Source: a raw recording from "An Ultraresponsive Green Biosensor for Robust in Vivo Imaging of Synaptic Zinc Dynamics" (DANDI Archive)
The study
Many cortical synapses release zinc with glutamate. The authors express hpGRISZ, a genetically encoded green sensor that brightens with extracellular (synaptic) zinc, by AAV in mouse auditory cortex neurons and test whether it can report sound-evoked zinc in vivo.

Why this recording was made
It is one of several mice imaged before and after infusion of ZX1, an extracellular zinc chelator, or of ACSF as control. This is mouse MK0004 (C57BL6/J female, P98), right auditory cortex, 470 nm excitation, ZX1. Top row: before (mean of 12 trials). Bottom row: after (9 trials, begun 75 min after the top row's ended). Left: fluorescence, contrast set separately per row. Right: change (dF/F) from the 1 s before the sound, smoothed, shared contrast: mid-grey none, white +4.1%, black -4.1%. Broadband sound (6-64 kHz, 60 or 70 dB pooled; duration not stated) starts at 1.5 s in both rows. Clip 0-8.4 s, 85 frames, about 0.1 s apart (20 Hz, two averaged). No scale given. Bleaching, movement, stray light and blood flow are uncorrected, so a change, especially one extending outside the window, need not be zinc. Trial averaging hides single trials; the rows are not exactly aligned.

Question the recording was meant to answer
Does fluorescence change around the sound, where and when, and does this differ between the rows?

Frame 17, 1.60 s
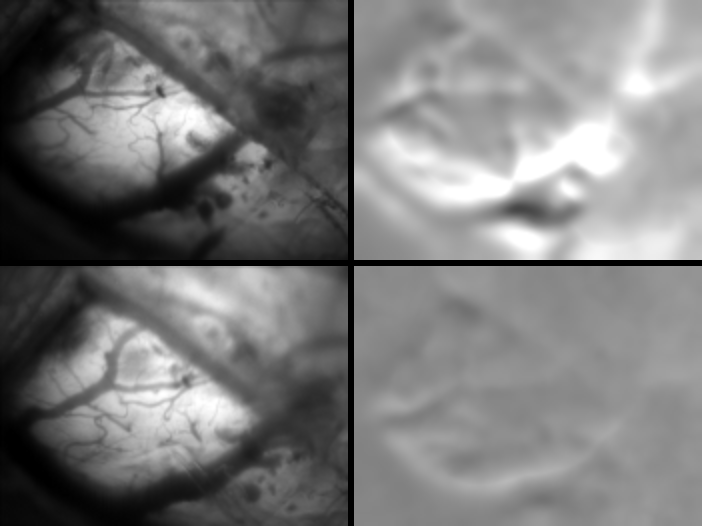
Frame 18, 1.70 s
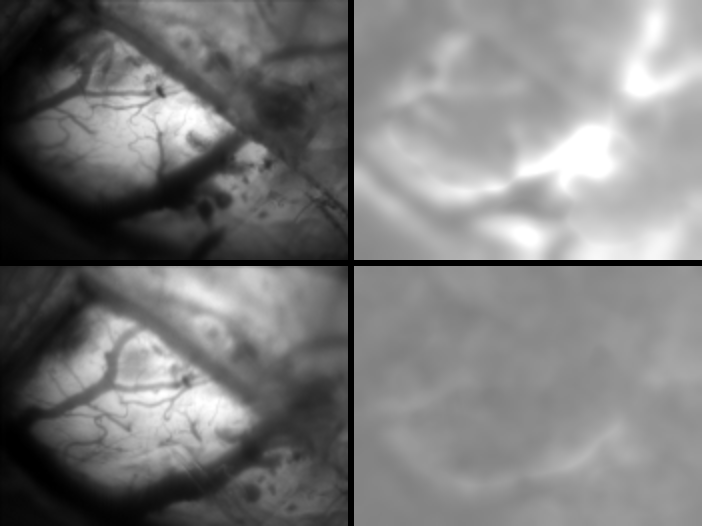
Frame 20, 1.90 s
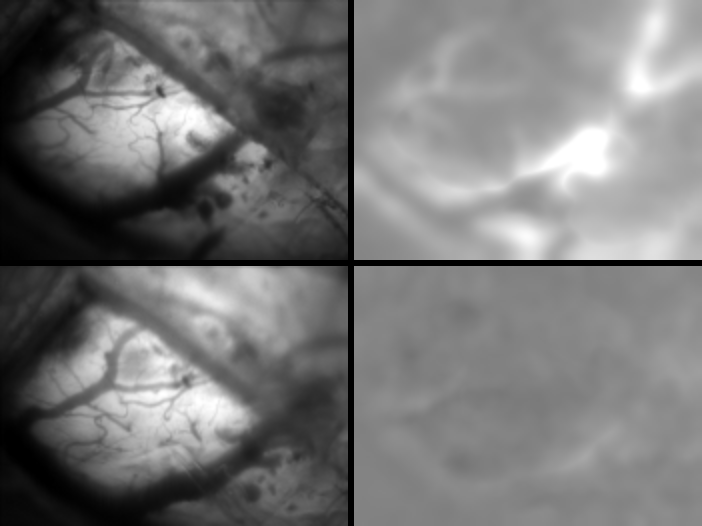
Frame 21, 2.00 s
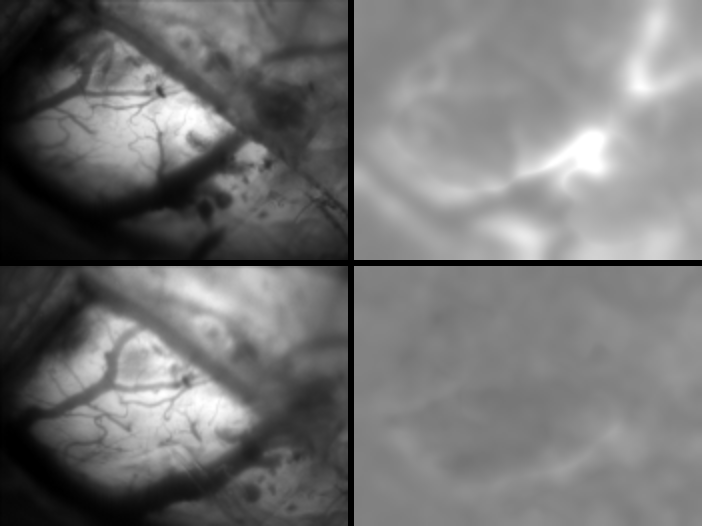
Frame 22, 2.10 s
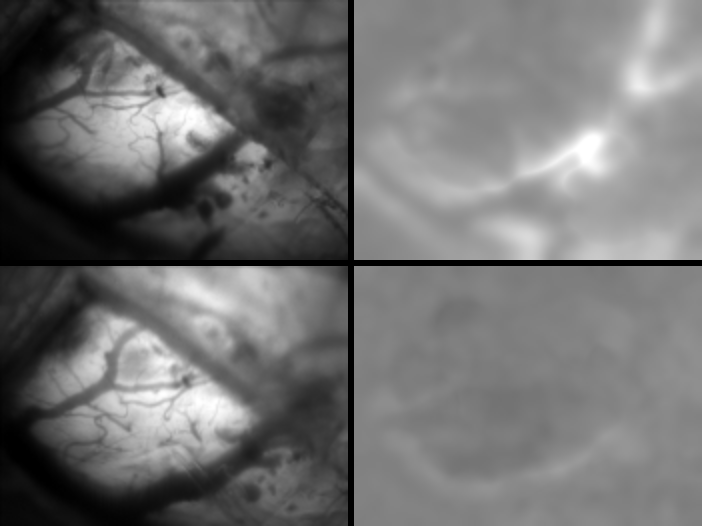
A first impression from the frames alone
Sound-locked brightening looks like light added over the tissue rather than a brighter sensor. Seen: within one 0.1 s step after sound onset, dF/F exceeds the +4.1% limit at the dark lower border and at a branched spot outside the window. Sensor-bright cortex between vessels rises only about 1% in its middle. The notes record a cortical mean near +2% at 1.7 s with only about 0.4% more fine-detail contrast. Known: zinc acting on a sensor should scale cortical signal and its contrast together, and should not favour dim tissue outside the window. Inference: an added light component locked to the sound, such as scatter, a reflection or a light leak opened by movement. If it is common in these mice, it could pass for sound-evoked zinc in an average over the whole window.

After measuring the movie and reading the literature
Sound-locked flash partly follows blood vessels
In one mouse of six, the flash seen when a sound starts is neither a plain zinc signal nor an even haze of light: some of it follows branching blood-vessel-like lines inside and outside the window, perhaps because blood and tissue shifted when the animal moved, though the cause was not tested.

One mouse of six shows this event, and no test here measured blood, movement of the body, or zinc. The count test I could run was mixed, so the claim is narrow.

In MK0004 a large brightening starts within 0.1 s of the sound and fades over about a second. The first reader was right that it is not what a zinc sensor should do: cortex centre rises 1.3%, the far end of the lower vessel 7.4%, a branched spot outside the window 6.4%, the dark border 10%.

The reader proposed light added over the tissue. Regressing raw change on baseline does give a positive intercept (4.8 counts, 3.6-6.6) beside a slope of 1.2%, and average contrast in bright tissue falls as a veil predicts. But an even veil cannot be the whole story. The dimmest pixels gain almost nothing, and simulated veil, veil plus gain, or blur reproduce only 3-4% of the local pattern. The log change shows branching lines. Outside the window a Y-shaped trunk brightens more, in raw counts, than both flanks in 4 of 4 cuts. In the window, the upper horizontal and left vertical vessels lose 6-8% contrast where surroundings rise 0.9-1.8%.

Most vessels do not behave so. Of 46 segments, 8 gain more light than their flanks, 13 fit a local veil and 25 go the way of a gain; about 3 of 40-46 occur without a flash. So blood loss, if real, is confined to some vessels and mixed with broader light changes.

The image jumps by about 0.1 pixel at 1.6 s, so tissue moved; the pattern outlasts the jump and peaks at frame 20. The inferred reading is a sound-triggered movement that changes the light path and empties some vessels. The nearest paper opened, PMC11931294, reports fast haemoglobin loss in large veins at locomotion onset; PMC12119086 reports GFP brightening attributed to vasoconstriction; sound-triggered twitches are also published. What is left as new is a sound-locked example.

After ZX1 a weak copy recurs by template at 6-10% strength, though not by the segment test. The before-after difference therefore need not be zinc. None of five other mice shows the flash, so it says little against the study.

Could processing produce it? Eight-bit display and trial averaging cannot draw a trunk at the right time; jitter between trials acts as blur, which explains 3%. The step survives trimming of trials, but the tail is inflated by a few. Single trials were not available, and the source paper could not be opened.

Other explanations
1. Spatially varying added light or a changed light path through movement (fluid, tilt, window edge, scatter): about 0.4 as the main part. For: positive intercept; 13 of 46 segments fit a local veil; bright-tissue contrast loss equals the rise; a smooth veil drawn from the data at 6 px explains 43% of the local pattern, though partly circular. Against: narrow vessel-like lines in raw counts, 8 of 46 segments of opposite sign. A frame-wide EVEN veil is excluded as sole cause: the dimmest pixels gain about 0.2-1 count, others up to 40.

2. In-plane shift, defocus or trial-to-trial jitter alone: about 0.08. For: 0.1 px jump, paired edges at frame 17; small diagonal vessels in the 8 could be shift residue, since their manual contrast loss was only about 1%. Against: blur explains 3%.

3. Zinc on the sensor as the main cause: about 0.03. For: largely lost after ZX1; 25 of 46 segments go the gain way. Against: largest at dim borders and under bone; after-ZX1 loss is confounded by time, state and 9 trials. A zinc share up to about 1% in cortex is not excluded.

4. Oxygenation rather than volume of blood: not separable with one wavelength; included in the best explanation.

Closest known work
PMC11931294 (opened), Eyre 2025, nearest: at locomotion onset haemoglobin falls fast in large draining and meningeal veins of awake mice. Same: early selective change in large surface vessels. Different: spontaneous running, multi-wavelength reflectance; here sound-locked, one-colour, haemoglobin not measured.

PMC12119086 (opened), Yogesh 2025: GFP brightens about 1% at locomotion onset, attributed to vasoconstriction, sometimes vessel-shaped. Same: the artefact kind. Different: mainly two-photon, V1 and ACC; sound not found in passages read.

PMC4181491 (opened), Gao and Drew abstract: most dural vessels constrict during locomotion while pial vessels dilate. Different: running; pial vessels go the other way.

PMC13326863 (opened): sounds trigger whisker and whole-body twitches, whisking latency 67-100 ms. A plausible trigger; no vascular signal in passages read.

PMC5876454 (abstract only): synaptic zinc and sound responses.

Left as new: at most a sound-locked example, in one mouse, in a zinc-sensor recording.

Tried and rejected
- Whole-frame regression on F0: intercept positive as predicted, but R2 0.11-0.18, so it cannot identify a veil.
- Pooled vessel-minus-flank: between gain and veil; vessels differ.
- Correlation of dlnF with darkness as evidence for vessels: dropped, because a veil predicts a higher value; its pre-sound value after ZX1 was also 0.16 against 0.25.
- Claim that the flash as a whole is a vessel tree: narrowed after 8 of 46 segments.
- Vessel-by-vessel contrast after ZX1: too noisy.
- Row-specific template after ZX1: circular, replaced by the cross-row template.
- Contrast loss of the trunk under bone: not detectable.
- The reader's '0.4% more fine-detail contrast': I find 1.3-1.8% LESS in bright tissue.
- Segment test for three of the other movies: output cut off, not used.

